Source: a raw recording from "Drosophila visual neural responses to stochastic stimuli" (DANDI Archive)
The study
The authors alter ion channel expression in single cell types of the fruit fly motion-detection circuit and ask how input timing sets the speed tuning of the direction-selective cells T4 (light edges) and T5 (dark edges). T4 receives excitation from Mi1 and Tm3 and inhibition from Mi4 and CT1.

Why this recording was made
It is one of many, apparently a genetic control going by its label (T4T5_GC6f_Mi4: Mi4 driver, no manipulation). A living female's optic lobe is imaged by two-photon (930 nm); T4 and T5 carry GCaMP6f, brighter when calcium rises. Left: fluorescence, fixed contrast. Right: dF/F against each pixel's 25th percentile in this clip, -65.8% (black) to +510.6% (white), dim pixels damped. The clip is the first 780 of 12762 raw frames, 4 averaged per frame: 195 frames, about 0.31 s apart, 0 to 59.69 s, assuming 13 Hz (the series header says 3 Hz, taken as an error). Visual stimuli were used in the session, but what was shown here is not stored. Scale not recorded; the view may be rotated or mirrored. Stored frames appear motion-corrected; 11 strongly shifted raw frames were moved back, so black margins and jumps can occur. Stripes or uniform flicker are probably stray stimulus light. Bleaching is uncorrected. The clip was not chosen for content.

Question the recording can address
Does fluorescence in the imaged field change during this minute and, if so, where and when?

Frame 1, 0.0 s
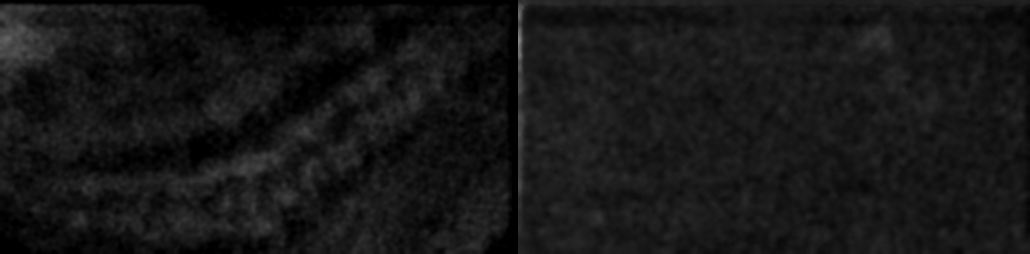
T4 and T5 are the first direction-selective neurons in the fly's motion pathway, and their calcium is what this recording follows. T4 dendrites in the medulla compare excitation from Mi1 and Tm3 with inhibition from Mi4 and CT1, arriving with different delays across neighbouring columns. T5 makes a similar comparison for dark edges in the lobula. Both send axons to four lobula plate layers, each tuned to one direction. When preferred motion depolarises a cell, calcium enters and GCaMP6f brightens within a fraction of a second. The study changes channels in input neurons to ask how their timing sets speed tuning; this fly, apparently with an unmanipulated Mi4 driver, should give the normal reference.

Here the labelled processes form curved, patchy bands along a dark gap, with a brighter patch at one corner. The bands are probably layered T4/T5 neuropil, their patchiness perhaps reflecting columnar arbors, but this view alone cannot separate dendrites from axon terminals or T4 from T5. The cells are mostly near resting calcium: dF/F is almost uniform and close to baseline. One small spot near the end of the inner band is slightly raised, which could be weak local activity or noise. The bright rim of the dF/F map is probably a motion-correction edge, not calcium.

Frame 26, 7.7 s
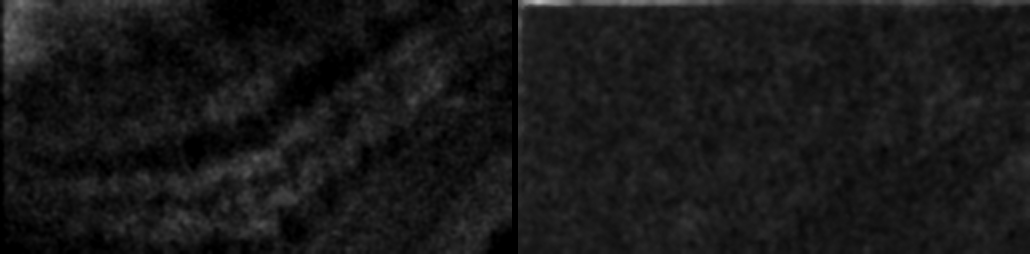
The T4/T5 population stays essentially at rest through this interval, with one brief, doubtful rise. Near 2.5 s, dF/F rises faintly in a strip that crosses the bands on their upward-curving side, with matching brightening in the fluorescence, and it has largely faded by 3.7 s. The optic lobe is retinotopic, so a strip running across layers would fit neighbouring columns driven from one part of the visual field. However, a corner of tissue well away from the strip brightens by nearly half in the same 0.3 s frame and fades with it, so a momentary change of focus is at least as likely as calcium. The rise is too weak to assign a preferred direction.

The small spot raised at 0 s is gone by 1.2 s, so it was at most momentary. From 5.2 to 7.7 s most of the neuropil stays near baseline; a faint elevation on the outer part of the bands at 7.7 s is barely above noise.

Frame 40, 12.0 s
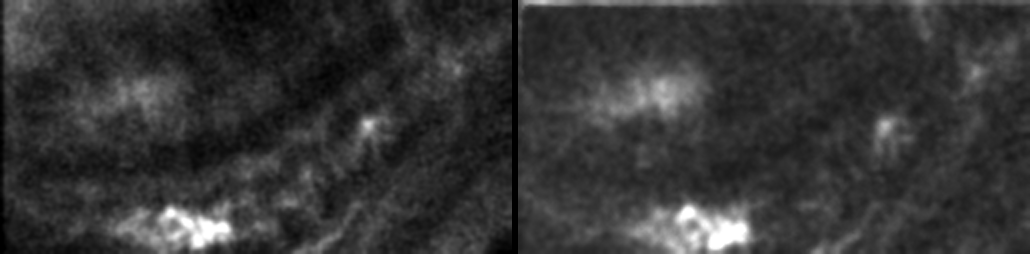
A strong calcium response now travels through T4/T5, and its timing points to a moving visual stimulus. From about 8.3 s the whole field, including the nearly unlabelled gap, brightens by a similar amount and keeps rising. Light added this evenly is probably stray light from the display, and other control recordings of the dataset brighten at nearly the same time. A scene that brightens as the cells respond would suit a light edge, and therefore T4 more than T5. Near 11.1–11.4 s two patches light up at the same end of the field, one in the outer of the two patchy bands and a more diffuse one across the dark gap. By 12.0 s both have advanced the same way along the curve, and the outer one is much brighter, while the neuropil between them stays near baseline. Because the map is retinotopic, an edge would recruit neighbouring columns in turn. Response in one band but not its neighbour fits one direction-tuned lobula plate layer; the diffuse patch may be dendrites of the same columns or another layer. Neither identity is established here.

Smaller rises on the upward-curving side begin with the light at 8.6 s, first in the inner band and then in the outer one until about 10.8 s, so they are probably stimulus-driven too. A compact spot appears there at 11.7 s. Thin processes that also brighten could be axons, or structures brought into focus by slight brain movement, which alone would not explain two patches advancing together.

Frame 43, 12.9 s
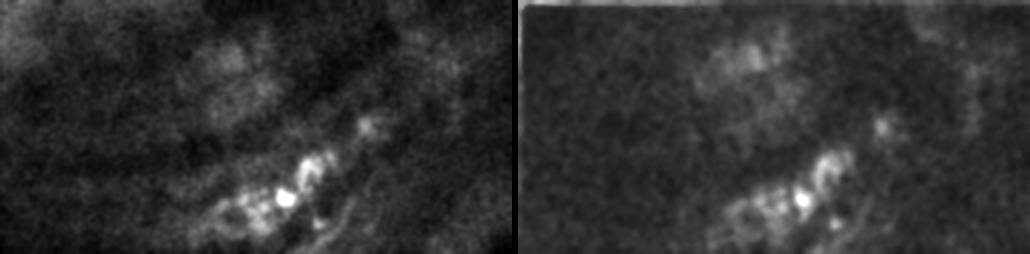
The calcium wave keeps moving through T4/T5, passing from one group of processes to the next. Each 0.3 s step brings new spots to life ahead of it on the upward-curving side, while processes behind fade over the following one or two steps, about as fast as GCaMP6f can report falling calcium. By 12.9 s the main response is weaker and stretched out, with its brightest spots near the front. The responding band breaks into bright spots around dark holes, which would suit clustered axon terminals. The diffuse patch across the gap advances the same way and dims, with a second faint area appearing beside it on the gap side, perhaps arbors of related columns.

The compact spot ahead and the thin process stay in place, which argues against brain movement and favours sequential retinotopic drive, probably from a moving stimulus. The spot's early, lasting activity needs another input or source.

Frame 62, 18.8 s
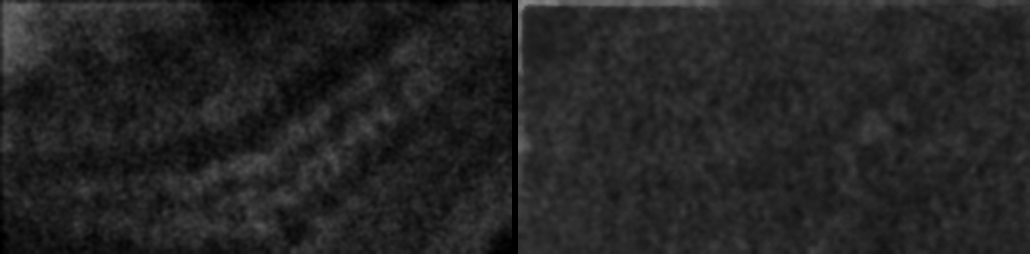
The T4/T5 response runs its course and calcium returns to rest, as expected once the drive has left these columns' receptive fields. At 13.8 s the active cluster has advanced along the same band to the compact spot, which now forms the bright leading end, while the processes that led the response at 12.9 s have mostly dimmed. Across the gap, activity has shifted the same way into a narrow strip pointing toward the band, strengthening the idea of matching columns, perhaps their arbors or connecting fibres.

By 14.8 s only a faint remnant persists near the front, so calcium extrusion and GCaMP6f decay clear most of the signal within about a second. The whole field, gap included, nevertheless stays brighter than before 8 s. That evenly added light, probably from a display that is still bright, should not be read as lasting calcium; a steady bright scene without a moving edge leaves T4 and T5 quiet.

A brief, isolated rise farther along the bands at 16.0 s could be a late remnant of the sweep or unrelated activity. At 17.2 s several small spots brighten for one or two frames together with the edges of the bands, which points to a change of focus. Faint elevations near the compact-spot site at 17.8 and 18.8 s are barely above noise. The resting bands reappear in place, so tissue displacement does not explain the loss.

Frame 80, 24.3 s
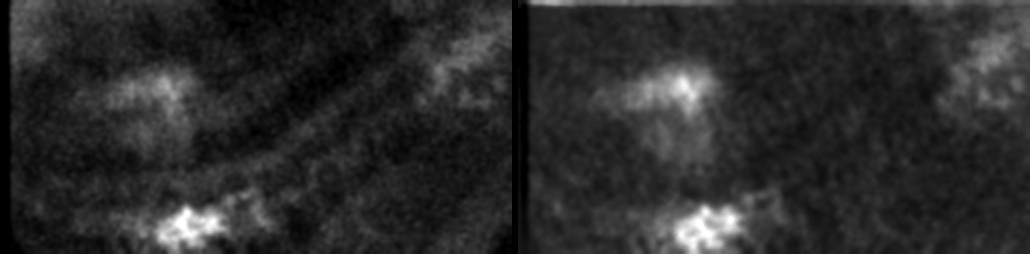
A second strong calcium response sweeps T4/T5, roughly 12 s after the first and in much the same order, which favours a repeated visual stimulus over spontaneous activity. After a brief rise in a thin curved process and nearby spots at 19.7 s, gone by 20.6 s and perhaps one axon firing or a structure brought into focus, the population rests. The evenly added stray light starts to fall from about 22 s, so this time the scene is probably darkening, as it would with a dark edge, which T5 reports. At 22.5 s a weak rise appears on the upward-curving side, and by 23.4–24.3 s activity has shifted toward the far end of the bands.

Meanwhile the opposite end of the field awakens at 23.4 s. By 24.3 s one cluster in the lower band, the outer band of the first sweep, blazes, and a diffuse patch lights up across the gap with a fainter area on its gap side, as before. That recurring pairing strengthens the idea of matching columns. The same zones answering both a brightening and a darkening scene would fit lobula plate layers, where T4 and T5 axons of one subtype end together [PMC6361130], better than dendrites, which for T4 and T5 lie in separate neuropils [PMC5582866]. Two separated active zones, shifting the same way, could reflect successive edges of a moving pattern. The quiet neuropil between them argues against stray light as the source of these patches.

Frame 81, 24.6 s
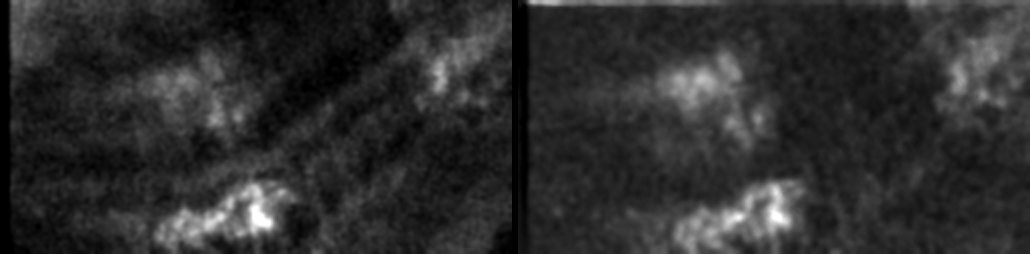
The second sweep moves on to the next T4/T5 processes within a single 0.3 s step. In the lower band, an arch of processes around a dark hole, only faintly active at 24.3 s, now carries the strongest calcium signal, while the cluster behind it has dimmed but not gone dark. Fast recruitment in front and a lingering tail behind is what a moving edge would produce: newly driven columns depolarise and admit calcium while earlier ones clear it and GCaMP6f slowly releases it. The hole is probably tissue without the indicator.

Across the gap, the trailing side of the diffuse patch and its gap-side area fade as small spots appear ahead. This parallel advance again fits retinotopically matched compartments, though dendrites and axons remain unidentified. At the far end, one spot brightens but the active zone largely stays put, so this step does not strengthen my suggestion of two edges travelling together.

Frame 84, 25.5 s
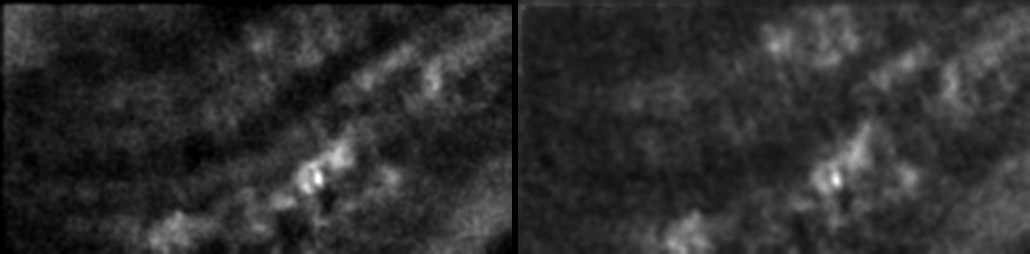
The second response travels on through T4/T5, with fresh processes recruited at the front while those behind clear their calcium within about two to three 0.3 s steps. In the lower band, peak activity passes from the arch to a compact ring-like cluster by 25.2 s, and by 25.5 s a narrow streak lights up ahead of it. The patch across the gap keeps pace, shrinking to one spot and then reappearing farther along, as expected if both compartments map the same moving visual feature.

New activity does not all follow this front. A strip of the inner band nearer the far end grows from 24.9 s while the outer activity there fades, and by 25.5 s its peak has shifted back toward the oncoming front, opposite to the main sweep. It may belong to another layer tuned to the opposite direction, driven by another part of the pattern. The cluster where the sweep began stops dimming by 25.2–25.5 s and stays moderately active. A corner of tissue far from it brightens steadily over the same frames, so a slight change of focus probably contributes, and a later edge entering is not needed to explain it.

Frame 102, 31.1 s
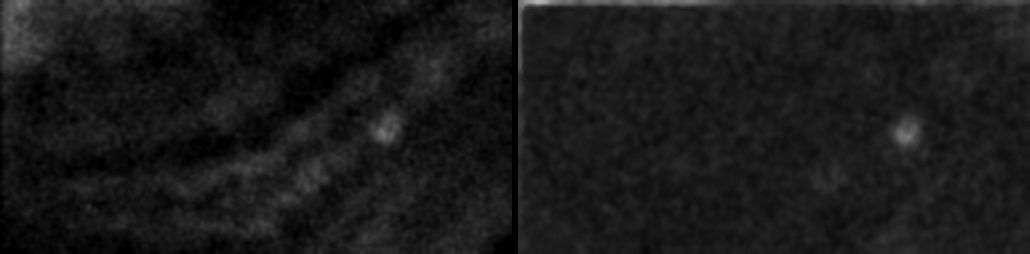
T4/T5 activity lingers in fixed places after the second sweep, then calcium falls back toward rest. The lower-band cluster where the sweep began stays strongly active to 27.4 s and dims by 28.3 s. The arch around the dark hole is active again at 26.2–27.4 s, and the ring-like cluster, which dips at about 26 s, rebrightens to a peak near 28.0 s. These sites stay where they are and overlap in time, so they do not form a second travelling front. Sustained drive in a few columns while the scene goes dark could cause this, but a change of focus probably adds to it, because the whole bands and a distant corner of tissue also look brighter until about 27 s. The earlier activity near the far corner is gone by 28.3 s. Across the gap, the signal is faint, diffuse and stationary.

The ring-like cluster lingers through 29.2 s, when separate inner and outer patches briefly appear nearer the far end; only traces remain at 30.2 s. The evenly added stray light has returned to its opening level by then, so the display is probably dark. From 30.8 s one rounded spot brightens alone, beside the site of the compact spot of the first sweep and slightly deeper in the tissue. It is probably a single terminal or small cluster firing spontaneously, though a structure shifted into focus is possible.

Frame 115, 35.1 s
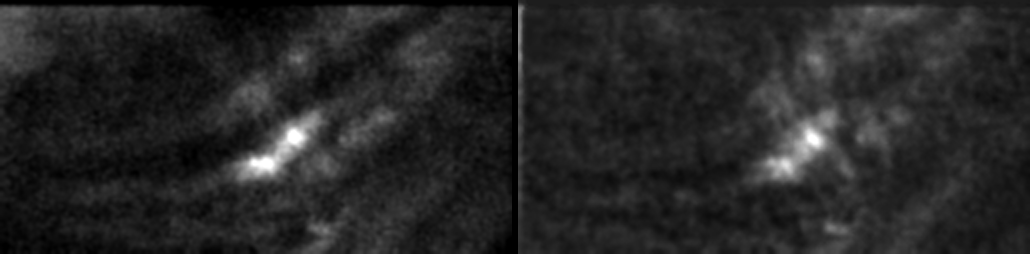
A third strong T4/T5 response begins about 10 s after the second, again favouring a repeated visual stimulus, but it engages different processes. Evenly added stray light starts to rise again at about 32 s, so the scene is probably brightening, as with a light edge driving T4. A diffuse patch well across the gap rises first at 33.5–33.8 s. By 34.5 s the strongest across-gap signal lies farther along and right beside the gap, when a small cluster in the bands also joins. By 35.1 s that patch has weakened and the inner band bordering the gap carries by far the strongest calcium, with weaker activity in the next band.

Neither earlier sweep peaked in this inner band, so another direction-tuned lobula plate layer may now be driven, perhaps by a stimulus moving differently. Between the last two steps activity shifts partly back toward where earlier sweeps began, which would fit reversed motion, but two steps cannot settle it. The tissue also shifts slightly around 33–35 s, though that alone would hardly brighten such dim bands so strongly.

The lone rounded spot lasted until 32.3 s and was gone by 33.2 s, still consistent with one brief spontaneous event.

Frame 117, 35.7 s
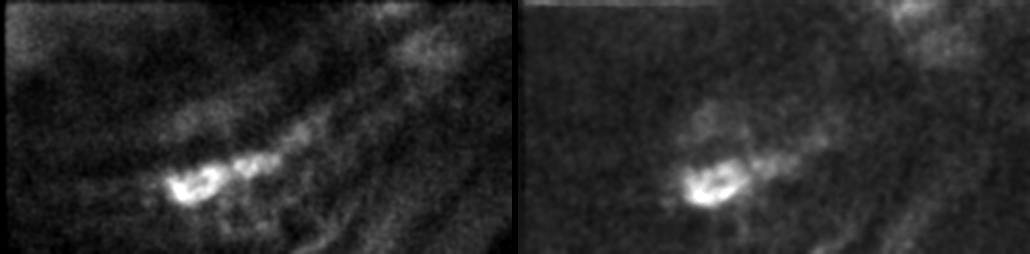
T4/T5 activity now runs the opposite way to the first two sweeps, and along a different band, which strengthens my suggestion of another direction-tuned layer driven by reversed motion. In the inner band bordering the gap, the strongest calcium passes in two 0.3 s steps from the upward-curving stretch to a cluster around a dark hole, nearer the end where the earlier sweeps began. Processes behind the front dim but stay above rest, as expected while calcium is cleared and GCaMP6f decays.

The signal across the gap moves the same way, but it is not the zone that answered most strongly before. It now hugs the gap, less than half as far from it as the main patch of the first two sweeps. Each direction thus has its own pair of zones, the outer two for the first direction and the two flanking the gap for this one. Terminals tuned to the four cardinal directions occupy four lobula plate layers, opposite directions lying side by side [PMC5582866], and diagonal motion activates the regions of two cardinal directions [PMC5047565]. Four such layers driven two at a time would fit this arrangement, though layer identity is not shown here.

Two patches at the far end also brighten, perhaps columns meeting another part of the pattern. The tissue shifts slightly, but far less than the activity travels.

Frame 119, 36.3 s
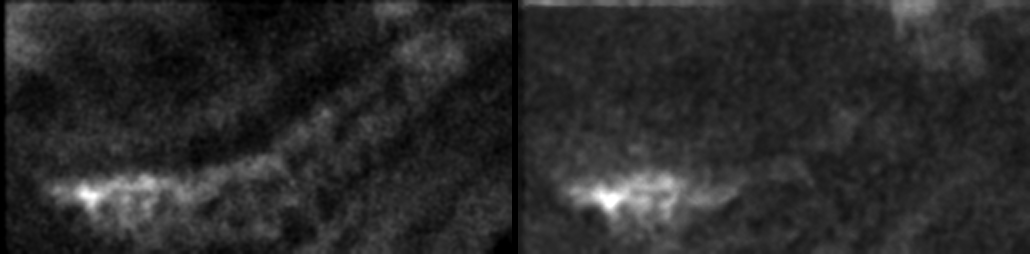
The reversed T4/T5 response keeps running along the inner band, in two 0.3 s steps, and reaches processes near the end where the earlier sweeps began. At 36.0 s calcium spans both the cluster around the hole, now dimming, and newly recruited processes ahead of it. By 36.3 s the peak is a compact spot farther on, the processes just behind it are still moderately active, and the old cluster is only faintly raised. Recruitment ahead of a tail that clears within about 0.6 s again fits a moving edge driving successive columns.

The active zone also widens outward from the gap, possibly because neighbouring layers lie close together here or broader arbors are in the plane, so activity is less clearly confined to one layer.

Across the gap, the signal fades to a small fraction of the inner band's but still advances roughly level with it. The pairing therefore holds weakly, with most of the matching processes perhaps outside the imaged plane, although light spreading from the bright band could contribute. The two far-end patches stay put, giving no support for a following edge.

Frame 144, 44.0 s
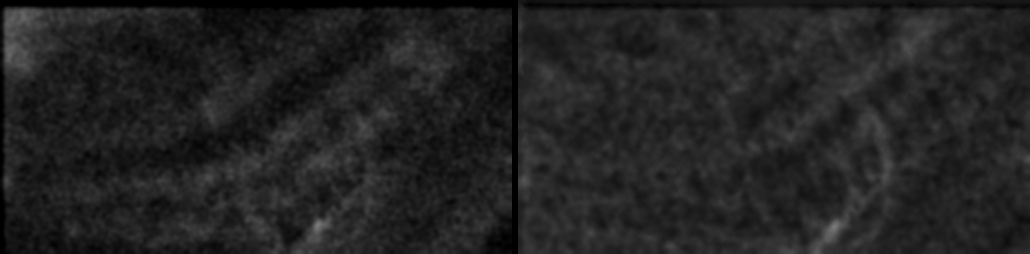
The third T4/T5 response ends quickly: the inner-band processes that were brightest at 36.3 s are at baseline by 37.5 s, so calcium clearance and GCaMP6f decay take about a second or less once the drive stops. The front leaves the field at the end where the first sweeps began by about 36.9 s, as expected if the moving feature has passed out of these columns' receptive fields. The added stray light then stays high and steady.

Activity on the upward-curving side outlasts it. At 37.5 s the far-end patches persist and a cluster in an outer band joins; by 38.8 s that cluster has become a compact bright spot while the patches have weakened, and it is mostly gone by 40.0 s. These sites stay in place, so they look like a few columns or cells with lasting or spontaneous activity rather than a following edge.

A thin curved process brightens at 38.8–39.7 s, again with its bright lower end at 41.5 s, vanishes by 42.8 s and returns at 44.0 s. Because faint outlines of the bands and a patch across the gap also emerge at 44.0 s, when the tissue shifts, structures moving into focus are at least as likely as an axon firing. That also favours focus for the similar event at 19.7 s.

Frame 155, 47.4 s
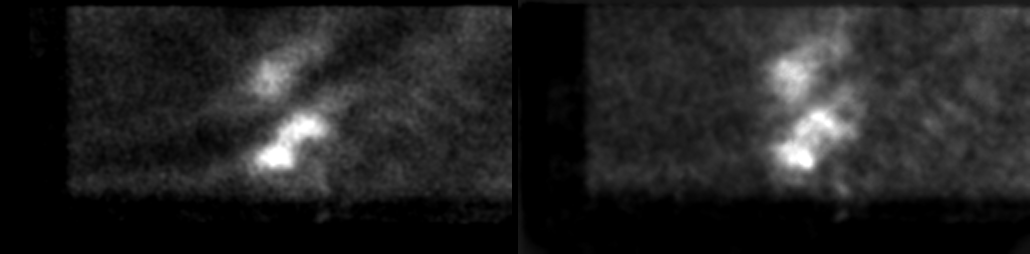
A fourth strong T4/T5 response begins about 13 s after the third and repeats its pattern, strengthening the case for a recurring visual stimulus that now moves opposite to the first two. After a rest from 44.6 to 45.5 s, calcium rises faintly across the gap at 46.2 s, as it did first in the third response. By 46.8 s, the inner band bordering the gap joins. By 47.4 s both zones are far brighter and have moved toward the end where the earlier sweeps began, consistent with one edge driving successive columns.

The across-gap signal again lies beside the gap, as in the later part of the third response, and is now much stronger, so the pairing of the two gap-flanking zones is clear. The same zones responding to the same direction again favour direction-tuned layers, still unidentified.

The brain shifts markedly from 46.8 s, perhaps because the fly moves, but the realigned gap stays nearly in place while activity travels along it. A brief far-corner patch could reflect that shift. The thin process fades by 44.6 s, leaving focus or firing unresolved.

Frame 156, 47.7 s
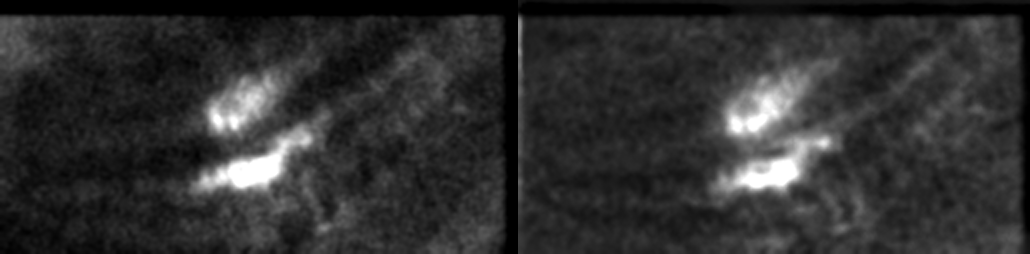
The fourth T4/T5 response strengthens and travels on, again toward the end where the first two sweeps began. In this single 0.3 s step, peak calcium in the inner band passes to a cluster with a small dim centre, a narrow streak lights up ahead of it, and the processes behind dim to a tail that is still active. This repeats the order of the third response, as expected if one edge drives successive columns and GCaMP6f decays behind it.

Across the gap, the patch advances the same way and grows stronger, with two compact spots at its front and a diffuse tail. Here the pairing holds more clearly than in the third response, again suggesting matching columns.

The brain shifts again, but the gap and a small fixed spot move less than the activity, so displacement alone does not explain the advance. Faint band outlines and the thin curved process reappear with this shift, which favours focus over axon firing for that process.

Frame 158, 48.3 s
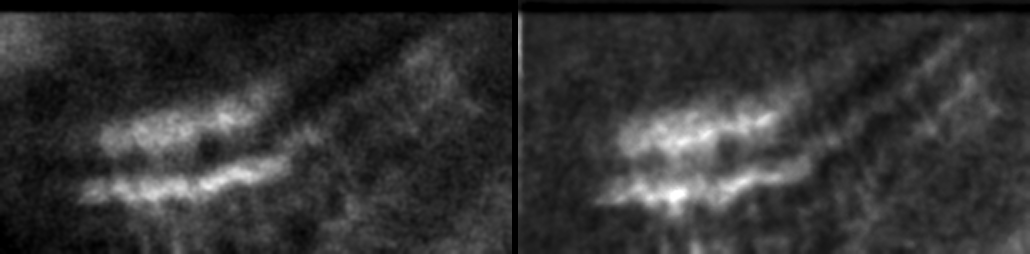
The fourth T4/T5 response now occupies a long run of columns at once, as the front recruits new processes faster than those behind can clear their calcium. In two 0.3 s steps, the leading edge moves on along the inner band toward the end where the first two sweeps began, while the tail dims but remains active. By 48.3 s the single intense cluster has become a continuous strip of lower peak signal, with one bright spot toward its front. GCaMP6f decay alone could leave such a tail, though brain movement during each averaged frame may also smear it.

Across the gap, the patch stretches and advances in step, its front almost level with the band's, which again supports matching columns. Weak signal also bridges the gap beside a dark hole, perhaps in connecting fibres, though out-of-focus light is possible. Short processes on the band's outer side brighten too, perhaps axons or neighbouring layers. The remaining tissue shift is much smaller than the advance.

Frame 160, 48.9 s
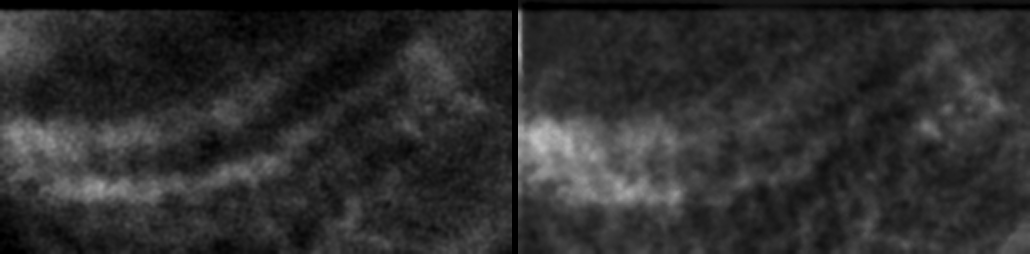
The fourth T4/T5 response reaches the end of the imaged tissue where the first two sweeps began, and starts to fade. At 48.6 s calcium peaks farther along the inner band, while processes on the upward-curving side fall close to baseline. By 48.9 s the peak across the gap lies at the field's edge, where the drive is probably passing to columns outside the view. The dark hole in the gap drifts far less than the activity travels, though that frame looks blurred, so movement may account for part of the dimming.

At 48.6 s active strands cross the gap between dark holes, joining the two zones. Resolved strands strengthen my connecting-fibre reading over out-of-focus light. They may be neurites linking compartments of the same cells, but the holes remain unidentified.

Small far-end spots persist and one brightens slightly, as far-end patches did in the third response. That recurrence makes a stimulus-linked source likelier than spontaneous firing, although the tissue shift leaves focus possible.

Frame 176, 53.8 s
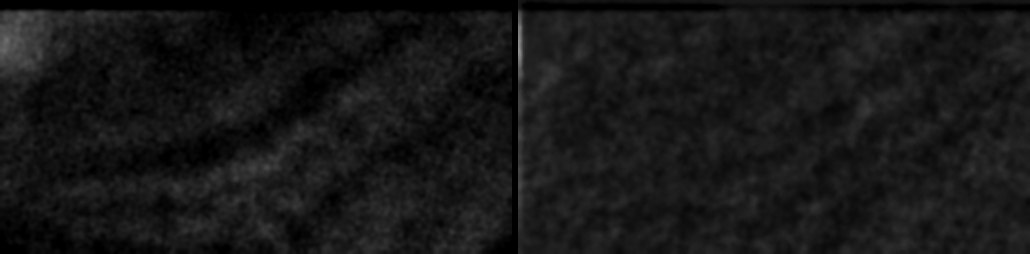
The fourth T4/T5 response ends, and the population returns to rest. Calcium at the end where the first two sweeps began falls sharply by 49.8 s and is near baseline by 52.3 s, consistent with the drive having left these columns while calcium clears and GCaMP6f decays.

Activity elsewhere lasts longer. From 49.8 to 51.4 s a patch across the gap near the far end brightens, peaks at 50.5 s and fades without advancing, while the far end of the inner band, then outer processes, are also raised. These could be columns with lasting drive, but both bands sharpen along almost their whole length and a formerly quiet corner brightens too. Such widespread change points to tissue moving into focus, probably with some real calcium on top. It also weakens my stimulus-linked reading of the far-end spots.

By 53.8 s dF/F is nearly uniform, and the whole field, including the gap, is dimmer. Most of that even loss is probably stray light disappearing as the display goes dark, a fall that other control recordings show at about the same time. A strong response during a darkening scene, in the zones and direction that also answered a brightening one, would fit T5 axons sharing layers with T4 axons of the same tuning.

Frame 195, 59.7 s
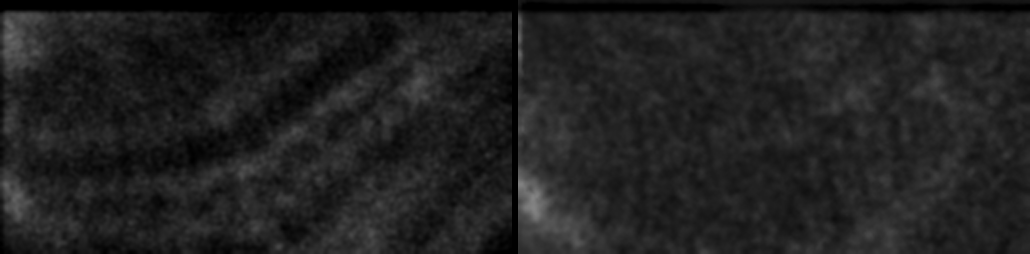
A fifth T4/T5 response probably begins as the clip ends, and it looks like the stimulus cycle starting over. The population rests through 55.7 s. A faint rise along the inner band at 56.6 s coincides with a tissue shift, so it may not be calcium. From about 57 s the evenly added stray light rises again, as it did before the first sweep, so the scene is probably brightening.

By 57.8 s separate clusters brighten in the inner and outer bands on the upward-curving side. By 58.8 s the inner cluster and a neighbour strengthen while the outer one fades, and by 59.7 s most of this is gone. Only then does calcium rise strongly at the end where the first two sweeps began, where processes brighten in the fluorescence too. Both the lead-in and this onset come 48.6 s after their counterparts at 8.6–10.8 s and 11.1 s, with similar places and the same interval between them. In another control fly a strong cluster likewise leads the first sweep and returns 48.6 s later, so the lead-in is very probably stimulus-driven, perhaps by another part of the same pattern.

The order suggests a return to the first direction and a light edge, but one frame of onset cannot show travel. The brighter corner tissue also changes at 59.7 s, so displacement may contribute.

